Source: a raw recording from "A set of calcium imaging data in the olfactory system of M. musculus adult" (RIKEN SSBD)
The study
In vivo two-photon GCaMP imaging of the adult mouse olfactory system, from sensory neurons to mitral/tufted cells. The collection was made to compare activity during nasal airflow (natural breathing, artificial sniffing or continuous flow) and during odors at several dilutions.

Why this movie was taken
It is one trial of many, not chosen for what it shows. It films olfactory bulb glomeruli; that the signal is from mitral/tufted cell dendrites is inferred, and the GCaMP variant is not recorded. Odor: benzaldehyde 1:2000 (inferred from the label 'bz2000'). Artificial sniffing, one cycle per 0.6 s (inferred). Stimulus times are not recorded; onset near 43 s is inferred from sampled trials of the series, and offset is unknown. Both panels show the same 461 x 24 µm strip, 0.66 µm per pixel, enlarged 3x. Top: fluorescence (gray), fixed contrast, lightly smoothed. Bottom: dF/F against the mean of 36-41 s, 4 µm blur: black no change, red +30%, yellow +80%, white +150% or more, blue -25%, cyan -50%. There are 271 frames, 0.103 s apart, each the mean of 3 scans, covering 36.0-63.9 s of a 70 s recording. Motion and bleaching are not corrected and detector offset is not subtracted, so movement or drift can appear as dF/F change.

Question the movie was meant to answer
Does fluorescence in this strip change during the trial and, if so, where, when and in which direction, and is there any modulation at the sniff rhythm?

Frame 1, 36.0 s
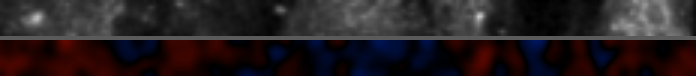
The strip crosses several glomeruli of the olfactory bulb, the neuropil balls where axons of sensory neurons sharing one odorant receptor type synapse onto the apical dendritic tufts of mitral and tufted cells. The GCaMP is probably in those tufts, so brightness would report calcium entering them through synaptic receptors and voltage-gated channels as the cells depolarise. Three or four mottled patches, tens of micrometres to about 100 µm wide, fit separate glomeruli. The dim gaps between them are probably periglomerular tissue or weakly labelled neuropil, and the few compact bright spots may be thick dendrites or small cell bodies.

In other work, each inhalation drives sensory neurons both by odor and by airflow pressure, while periglomerular and short-axon cells inhibit the tufts, so a glomerulus can be excited, suppressed or paced by the sniff. Here artificial sniffing at about 1.7 Hz continues while benzaldehyde is expected near 43 s, testing which of these each glomerulus shows.

For now the tufts appear to be at rest. Resting fluorescence outlines the glomeruli, and dF/F consists of weak, scattered rises and dips that mostly ignore their borders. These could be noise, slight movement or ongoing sniff-driven activity; one frame cannot separate them.

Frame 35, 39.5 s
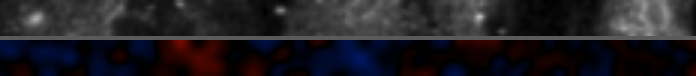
The tufts of both end glomeruli are already paced by the artificial sniff, before odor is expected. Calcium in the end glomerulus with the large compact spot rises and falls about once per 0.6 s, from roughly 8% below to 10% above baseline, with highs near 36.1, 36.6, 37.2, 37.9, 38.5 and 39.1 s. The brightest glomerulus, at the opposite end, swings almost together with it, within about 0.05 s and by a similar amount. This qualifies my earlier reading that the fluctuations mostly ignore borders.

Airflow is the plausible source: in other work, sensory neurons respond to the mechanical pressure of breathing, and the resulting rhythm passes through the bulb (PMC8007577). Each inhalation would then release glutamate onto all the sister tufts of a glomerulus at once.

The middle glomerulus barely follows, by only about 3%, and the dim tissue swings by about 6%, so neither a uniform brightness change nor bulk movement explains the rhythm. Landmarks shift by no more than about 0.2 µm at the sniff rate. No sustained response has begun.

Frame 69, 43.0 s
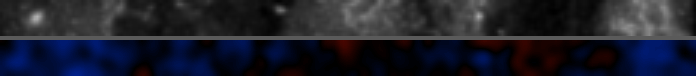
The tufts of both end glomeruli keep following the airflow, and nothing odor-like has started. Calcium in each still swings from about 10% below to 5-10% above baseline, with highs near 40.9, 41.5, 42.1 and 42.6 s and lows at 40.5, 41.2, 41.8, 42.4 and 43.0 s. The two glomeruli remain in step, as expected if one inhalation drives both sets of sensory axons. Their average level slips by only a few percent, which could be bleaching, so there is no suppression before the expected onset.

The middle glomerulus again shows little rhythm, but it rises alone to nearly 10% at 41.0 s and is back to baseline by 41.3 s. A small spontaneous burst in its tufts would fit, since the end glomeruli do not change their cycle then. The dim tissue and the patch beside the dark gap drift up to about 7% near 41.4 s and also return.

The frame at 43.0 s catches both end glomeruli low, at the bottom of their ordinary sniff cycle.

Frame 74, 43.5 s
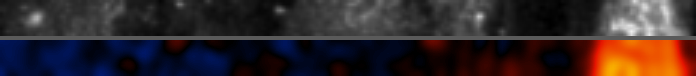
The tufts of the brightest glomerulus are now strongly excited, very probably by benzaldehyde reaching sensory neurons whose receptor binds it. After an ordinary airflow rise to about 7% at 43.2 s, calcium should fall again, but it climbs to 10% at 43.4 s and jumps to about 50% above baseline by 43.5 s. The steep step within about 0.1 s suggests synchronous sensory input, with GCaMP's own rise time setting part of the slope. The response stops sharply at the glomerular border and its mottled texture stays in place, so focal shift is an unlikely cause. The faint rise just outside could be scattered light.

The other glomeruli do not join in, as expected if their receptors bind this odor poorly. The one with the large compact spot makes one more airflow cycle, from about 7% below baseline at 43.0 s to 11% above at 43.2 s and back to 6% below by 43.5 s. Its drive from the nose is so far unchanged.

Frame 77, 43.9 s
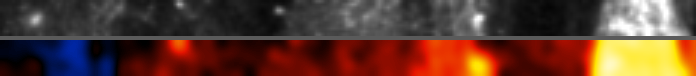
Benzaldehyde input now recruits a second, slower group of tufts. The brightest glomerulus reaches about 85% by 43.6 s and 105% by 43.9 s, so its fast rise is nearly over. As it levels off, the neuropil between the middle glomerulus and the dark gap starts to respond: first at its compact bright spot at 43.6 s, then across its width, reaching about 30-40%, with more near the spot. This patch is probably a separate glomerulus with lower-affinity receptors, though slower synaptic recruitment could also explain its 0.1-0.2 s lag. The spot may be a thick dendrite or a tufted or periglomerular cell; slight movement could exaggerate its rise.

The middle glomerulus turns weakly positive only by 43.9 s, and the dim tissue rises by about 10%, up to 20% in one part, which revises my remark that the others do not join in.

The far end glomerulus misses a beat: its next airflow burst was due near 43.8 s, but its tufts stay about 10% low. Something now blocks its airflow drive, either inhibition within the bulb or odor silencing its own sensory neurons.

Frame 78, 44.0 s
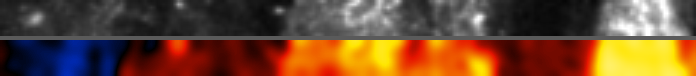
The tufts of the middle glomerulus now join the benzaldehyde response in one abrupt step, from barely above baseline to about 40-80% within 0.1 s. Its mottled neuropil brightens in place and the rise stops at its border with the dim tissue, so calcium entry explains it better than movement. This corrects my suggestion that its receptors bind the odor poorly.

The step follows that of the brightest glomerulus by about 0.5 s, nearly one sniff. A second odor-laden inhalation could have brought its tufts to threshold, or its input may come late within the same sniff. The steepness suggests synchronous recruitment rather than slow spillover. The slower patch beside it also gains, while the brightest glomerulus slips to about 90%.

The far end glomerulus stays about 10% low across most of the neuropil beside its spot. It has now passed its expected airflow peak without rising, so this is suppression and not a sniff trough. Lateral inhibition or direct silencing of its sensory neurons by the odor could cause it.

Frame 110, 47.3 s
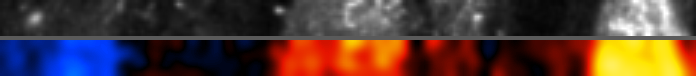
Benzaldehyde now reaches the tufts as one burst per sniff, and three glomeruli answer it differently. The middle and brightest glomeruli pulse every 0.6 s by about 35-40%. The middle one peaks near 130% at 44.6 and 45.1 s, overtaking the brightest, then averages about 65% by 47 s. The brightest peaks near 115% at 44.3 s and its average sinks from about 100% to 70%. The slower patch fades to about 20%, and the dim tissue loses its small rise. Receptor adaptation, transmitter depletion or growing periglomerular inhibition could cause these declines.

The brightest glomerulus peaks about 0.25 s before the middle one and roughly 0.15 s earlier in the sniff than its own airflow pulses did. More sensitive receptors reaching threshold sooner would fit, and the different timing argues against movement.

The far end glomerulus sinks to about 23-25% below baseline and loses almost all of its airflow rhythm, from about 15% to 1-2%. The dim tissue keeps its rhythm, so airflow itself continues. Lateral inhibition is possible, but in other work suppressed mitral/tufted calcium nearly always came with reduced glutamate input (PMC8059884), which favors silenced sensory axons.

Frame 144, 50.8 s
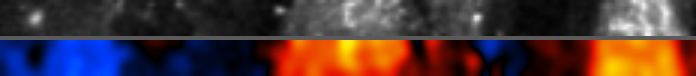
The two excited glomeruli keep pulsing with each odor-laden sniff while their responses slowly weaken. In the brightest glomerulus the peaks slide from about 85% near 47.9 s to 70% near 50.3 s and the troughs from about 50% to 30%, continuing a decline that began soon after its first peak. The middle glomerulus swings between about 40-50% and 70-90%; its average slips from about 65% to 55-60%, so most of its adaptation is already over. Receptor adaptation, transmitter depletion or local inhibition could each act at a different rate in each glomerulus. In other work, weaker glomerular responses after long odor exposure were traced to reduced peripheral input (PMC4585128).

The far end glomerulus stays about 22% below baseline with only a trace of the sniff rhythm, so its suppression does not fade as the brightest response weakens. Its large compact spot falls much less, perhaps because it is a cell body or process outside the suppressed circuit.

The slower patch remains about 15-20% raised. The paired rise and dip beside its bright spot fit a local shift of 1-2 µm.

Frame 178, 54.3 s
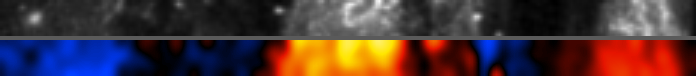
The two excited glomeruli settle into a nearly steady, sniff-paced response, each at its own moment in the cycle. Tufts in the brightest glomerulus pulse between about 25-30% and 60-70%, and their average falls only from about 53% to 46%. Those in the middle glomerulus pulse between about 42-50% and 80%, with an average near 60% that gains a few percent at most. The middle peaks still follow the brightest ones by about 0.25 s, so a single view can catch one high and the other low. At 54.3 s, for example, the brightest is near its trough while the middle is still high.

The steady pulses mean odor is still entering the nose with each inhalation, after about 10 s. The slower loss in the brightest glomerulus than at first suggests that most adaptation has run its course. The small upward creep in the middle one could reflect weaker inhibition, but it is too slight to rely on.

The far end glomerulus stays suppressed and almost unpaced, lifting only from about 23% to 19-20% below baseline. The slower patch remains weakly raised.

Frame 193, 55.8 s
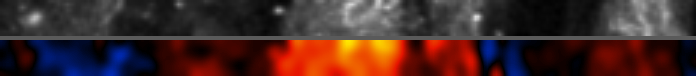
The sniff-paced odor bursts now fail in the brightest glomerulus, which suggests that benzaldehyde is leaving the nose. Its tufts pulse fully at 54.5 and 55.1 s, to about 60% from troughs near 22%. The next burst, due near 55.6-55.7 s, reaches only about 27%, and calcium is down to about 10% by 55.8 s. Recordings of odor delivery would be needed to confirm offset.

The middle glomerulus keeps its later place in the cycle, peaking at about 75% at 54.8 s and 68% at 55.3 s. Its next rise is weak, only about 45% at 55.8 s. Sharply bordered neuropil peaking about 0.25 s apart argues against movement; differing odor sensitivity or local inhibition could set the delay.

The far end glomerulus begins to escape its suppression at the same time. Its tufts hold about 20% below baseline through 55.6 s, then rise to 15% below at 55.7 s and 7% below at 55.8 s. Odor clearance freeing its sensory neurons, or inhibition lifting as the excited glomeruli quieten, would both fit, but the release so far rests on two frames.

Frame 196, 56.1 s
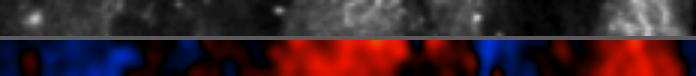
Airflow drive returns to the far end glomerulus as the odor response collapses. Its tufts rise to near baseline at 55.9 s, then slip to about 8% below at 56.1 s. This small peak falls where its pre-odor rhythm predicts one, so the dip afterward is probably its own sniff cycle resuming and not renewed suppression.

The brightest glomerulus sinks to about 5% above baseline at 55.9 s, recovers slightly by 56.0 s, then steps up to about 20% at 56.1 s. A rise within 0.1 s suggests synchronous sensory input from a new inhalation. It comes about 0.5 s after the small 55.6 s peak, compatible with the 0.6 s cycle, but whether remaining odor or airflow drives it is unclear.

The middle tufts decline smoothly from about 45% to 23%, their lowest since recruitment, without the burst that was due near 55.9 s. The gradual fall fits calcium clearance and indicator decay, so odor input to these axons has probably stopped.

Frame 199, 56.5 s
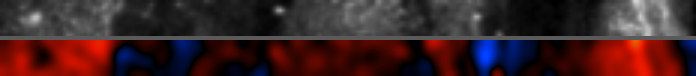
The far end glomerulus abruptly passes from suppression to excitation. Its tufts are still 5-10% below baseline through 56.2 s, turn positive across the glomerulus at 56.4 s and reach about 20% above by 56.5 s, stopping at its border. The large compact spot changes less, which argues against a general brightening. The pulse comes one sniff after the small 55.9 s peak, at the same point in the cycle as its pre-odor bursts, so synchronous airflow-driven input is the likely trigger. It exceeds the earlier airflow peaks, so post-inhibitory rebound or relief of odor-suppressed sensory neurons may add to it.

The middle glomerulus meanwhile sinks smoothly from about 23% to 8%, its lowest since recruitment, as its calcium clears without a new burst. Together these reversals suggest benzaldehyde is leaving the nose, although offset is not recorded.

The brightest glomerulus holds near 20%, so the switch does not need it to quieten further. This weakens lateral inhibition from the brightest glomerulus as the sole cause; fading middle-glomerulus activity fits the timing better, but does not prove a link.

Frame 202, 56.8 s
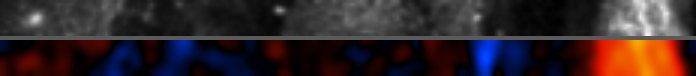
The brightest glomerulus takes another burst of input while the far end glomerulus clears its calcium. Tufts in the brightest one climb from about 20% at 56.5 s to 38% at 56.7 s and 45% at 56.8 s, within fixed borders. This rise follows its 56.1 s step by roughly one 0.6 s cycle, so it is still sniff-paced. It builds over 0.2-0.3 s and goes higher than the last pulse. Residual benzaldehyde could still drive these axons, but airflow alone also paced them before odor, by a smaller amount.

The far end tufts fall from about 17-20% at 56.5-56.6 s to near baseline by 56.8 s, fitting calcium clearance after one burst. Before odor the two end glomeruli rose and fell together; now one climbs as the other falls. Renewed lateral inhibition from the brightest glomerulus could cause this, but a later input to the brightest one explains it equally well.

The middle glomerulus settles from about 8% to near baseline without a new pulse, so its odor response has probably ended.

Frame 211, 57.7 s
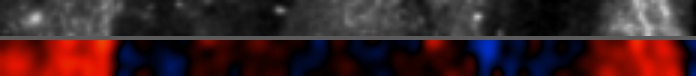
The tufts of both end glomeruli are now paced by the artificial sniff in nearly opposite phase, although before odor they moved together. The far end glomerulus rises across its width from slightly above baseline at 56.9 s to about 25% at 57.1 s, decays to about 8% by 57.4 s, and climbs again to about 27% by 57.7 s. With its 56.5 s pulse, that makes three high points about 0.6 s apart, at the same point in the sniff as before odor. Airflow therefore explains the rhythm, while rebound or reduced inhibition may explain why it rides higher.

The brightest glomerulus peaks at about 45% near 56.8 s and again near 57.4 s, with lows of about 30% at 57.1 s and 20% at 57.7 s. It is the one whose timing has moved, by about 0.3 s. A slow residual odor input, or inhibition arriving when the far end glomerulus fires, could delay it; these frames cannot say which. Opposite phases argue against movement or a common brightness change.

The middle glomerulus stays near baseline without a clear pulse, so airflow alone seems to drive it little.

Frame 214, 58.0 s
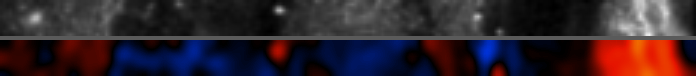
The two end glomeruli complete another half-cycle of their alternation. Tufts in the far end glomerulus lose calcium smoothly, from about 27% at 57.7 s to about 6% by 58.0 s, fitting clearance and indicator decay after one burst. Those in the brightest glomerulus climb from about 20% to 36% by 57.9 s and level off, extending its peaks near 56.8 and 57.4 s by one more cycle. This peak is lower than the last two, so its extra drive may be running down. Both changes stop at the glomerular borders.

Since baseline is the mean over several pre-odor sniffs, a plain return to airflow pacing should swing around zero, yet both glomeruli have pulsed mostly above it since 57 s. Residual benzaldehyde could lift the brightest one, and rebound or reduced inhibition the far end one; drift could also contribute.

The middle glomerulus slips to about 5% below baseline, perhaps mild after-suppression, but this is close to its noise.

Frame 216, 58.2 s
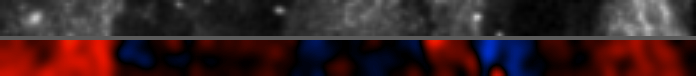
The tufts of the far end glomerulus receive their next burst while those of the brightest glomerulus lose theirs, so the alternation continues. Far end calcium rises across the glomerulus from about 6% to 15% at 58.1 s and 24% at 58.2 s, nearing a fourth high point roughly one 0.6 s cycle after the last. Its sharp border and the smaller change in the compact spot again fit synchronous sensory input, probably driven by airflow.

The brightest glomerulus falls from about 34% at 58.0 s to 24% at 58.1 s and 13% at 58.2 s. A fall this quick means its input has stopped for this cycle and the indicator clears fast; local inhibition may help. This trough is deeper than that at 57.7 s, perhaps because residual odor drive is fading.

The middle glomerulus returns near baseline, and the dim tissue rises with it. The after-suppression I suggested was therefore probably noise or a slight shared shift, although the dim tissue also has a weak sniff rhythm of its own.

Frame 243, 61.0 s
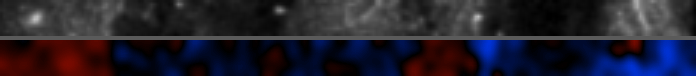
The brightest glomerulus gradually loses its sniff-paced bursts, while the far end glomerulus gives its largest airflow pulses yet. Pulses in the brightest one shrink cycle by cycle, peaking at about 23% near 58.5 s, 11% near 59.1 s and 0% near 59.8 s, as its average sinks. Its tufts fall below baseline from about 59.4 s and lie about 10-13% low with hardly any rhythm by 60.7-61.0 s. Clearing benzaldehyde explains the shrinking excitation, but not the missing rhythm, because airflow alone paced these tufts before odor. Adapted sensory neurons, depleted transmitter or lasting inhibition would explain that loss; bleaching or focal drift could deepen the drop but not remove the beat.

The far end tufts peak at about 30-35% once per 0.6 s, near 58.3, 58.9, 59.6, 60.1 and 60.7 s, and fall to about 7-14% between. The pulses are larger than before odor and ride above baseline, which fits rebound or released inhibition added to airflow drive. They keep growing as the brightest glomerulus quietens, but the two need not be linked.

The middle glomerulus stays at or slightly below baseline.

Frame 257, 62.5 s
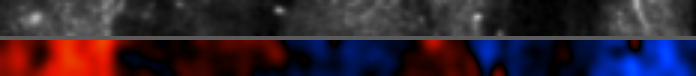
The far end glomerulus keeps following the artificial sniff. Its tufts peak at about 25% near 61.3 and 61.9 s and 35% at 62.5 s, and fall to about 3-7% near 61.6 and 62.2 s, one burst per 0.6 s cycle. Its large compact spot changes much less, and landmarks barely move at this rhythm, so synchronous sensory input, probably from airflow, fits better than movement. The average still sits above the pre-odor level, perhaps because of rebound or reduced inhibition.

The brightest glomerulus stays about 10-17% low, slightly deeper by 62.5 s, and its rhythm has shrunk to a few percent or less from about 13% before odor. In a separate trial of this strip with raised airflow in place of odor, the same glomerulus also ended low but kept its sniff rhythm. Losing the rhythm here therefore points to an odor effect, such as adapted sensory neurons or lasting local inhibition, more than to bleaching or drift.

The middle glomerulus remains slightly below baseline with only a trace of rhythm, consistent with weak airflow drive.

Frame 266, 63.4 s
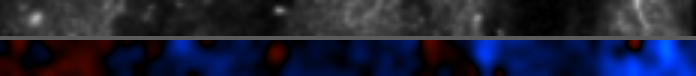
The far end glomerulus completes another airflow cycle, and its tufts now settle closer to their pre-odor level. Calcium falls from about 35% at 62.5 s to 13% at 62.9 s, rises across the glomerulus to about 24% at 63.1 s, then decays to about 5% by 63.4 s. The peaks are again 0.6 s apart and keep the timing they had before odor. The smaller peak and lower trough suggest that rebound or reduced inhibition is fading, though one cycle cannot establish a trend.

The dim tissue beside it weakly follows the same swings. It kept this rhythm while odor silenced the far end glomerulus, so scattered light from that neighbor is not the main source. It is probably weakly labeled glomerular neuropil with airflow input of its own.

The brightest glomerulus stays about 17% low on average with no pulse through that full cycle, so even its airflow pacing has gone. Lasting inhibition or adapted sensory input fits best; bleaching and focal drift may add to the low level. The middle glomerulus stays near or slightly below baseline, almost unpaced.

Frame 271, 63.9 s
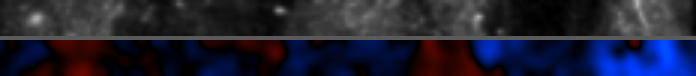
The far end glomerulus takes one more airflow-paced burst, and its tufts then clear calcium back toward their pre-odor level. Calcium rises from about 5% at 63.4 s to nearly 20% at 63.7 s, 0.6 s after the 63.1 s peak. It falls to about 5% by 63.9 s, slightly below baseline around the compact spot. Successive peaks have shrunk from about 35% to 24% and 18%, strengthening the idea that rebound or released inhibition is fading, although slow drift could also lower them. The dim tissue again follows faintly.

The brightest glomerulus stays about 17% low on average with no pulse. The middle glomerulus is near baseline and the patch beside it slightly above, so uniform bleaching is an unlikely main cause. Lasting inhibition or loss of airflow drive fits. One bright process holds its level while the surrounding tuft dims, so either the cells differ or local focal drift contributes.

Neighbouring glomeruli thus end in different states: one paced by airflow, one depressed and without the airflow rhythm it had before odor, and one near rest after its odor response.

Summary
In this strip, olfactory sensory axons drive what are probably mitral/tufted dendritic tufts within separate glomeruli, while local circuits may inhibit them. GCaMP reports the resulting calcium. Before odor, the artificial sniff already paces both end glomeruli in step, by about 13-15% peak to trough. From 43.4 s, benzaldehyde probably excites the brightest glomerulus, which peaks near 115% at 44.3 s. A neighbouring patch follows at 43.6-43.9 s, and the middle glomerulus steps up at 44.0 s to about 130% near 45 s. Both main responders then pulse with every sniff, by 35-40%, while their averages decline early and more slowly later. The far end glomerulus instead falls to about 23-25% below baseline and loses nearly all of its sniff rhythm. From about 55.6 s the odor bursts fail, probably as odor leaves the nose, though offset is unrecorded. The middle glomerulus returns to baseline by 56.8 s. The far end glomerulus resumes airflow pulses above baseline from 56.4 s. The brightest pulses weakly until about 59.8 s, drops below baseline and loses its rhythm. Receptor tuning, adaptation and inhibition could produce these courses; the movie does not separate them.

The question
Yes. Fluorescence changes by glomerulus: two glomeruli and the patch between them and the dark gap rise at 43.4-44.0 s, the dim tissue rises briefly by about 10%, and the far end glomerulus is suppressed until about 55.7 s. The 44.0 s frame shows the contrast. Modulation at the sniff rhythm (1.67 per second) is clear in all periods, but not everywhere: both end glomeruli before odor, the brightest and middle during odor, and the far end glomerulus to the end. The middle glomerulus shows only about 3% without odor. Landmarks move by about 0.2 µm or less at this rhythm and the glomeruli peak at different times, so movement does not explain it. In a separate trial of the same strip with raised airflow, both end glomeruli and the dim tissue were excited and the middle one was not, which supports airflow as the drive. The late depression of the brightest glomerulus has similar size in that trial, so it is probably physiological, but its texture changes only here and focal drift may contribute.

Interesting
1. The brightest glomerulus changes its place in the sniff: in step with the far end glomerulus before odor, about 0.15 s earlier during odor, and nearly opposite at 57-58 s. The middle one peaks about 0.25 s after it during odor. I am confident of the timing, not its cause. Input latency set by receptor sensitivity, or inhibition, could do it. Averaging by recorded sniff phase, then varying sniff rate and blocking GABA receptors, would test it.

2. The far end glomerulus loses its airflow rhythm during odor, then resumes it with unchanged timing and larger pulses, peaking near 35% at 59-61 s and shrinking to 18% by 63.7 s. It did not overshoot after raised airflow ended. The sequence is clear, the mechanism a guess. In other work mitral/tufted suppression usually came with reduced glutamate input (PMC8059884), so odor may silence its sensory neurons; rebound or released inhibition could add the overshoot. Imaging sensory axons alongside tufts, with GABA blockers, would separate these.

3. The brightest glomerulus, paced by airflow before odor, ends with almost no rhythm (about 1%), yet after raised airflow it ended low and still paced. Odor may therefore leave its sensory neurons adapted or its tufts inhibited for seconds. This rests on one trial each. Repeats, a longer recovery period and axon imaging would test it.

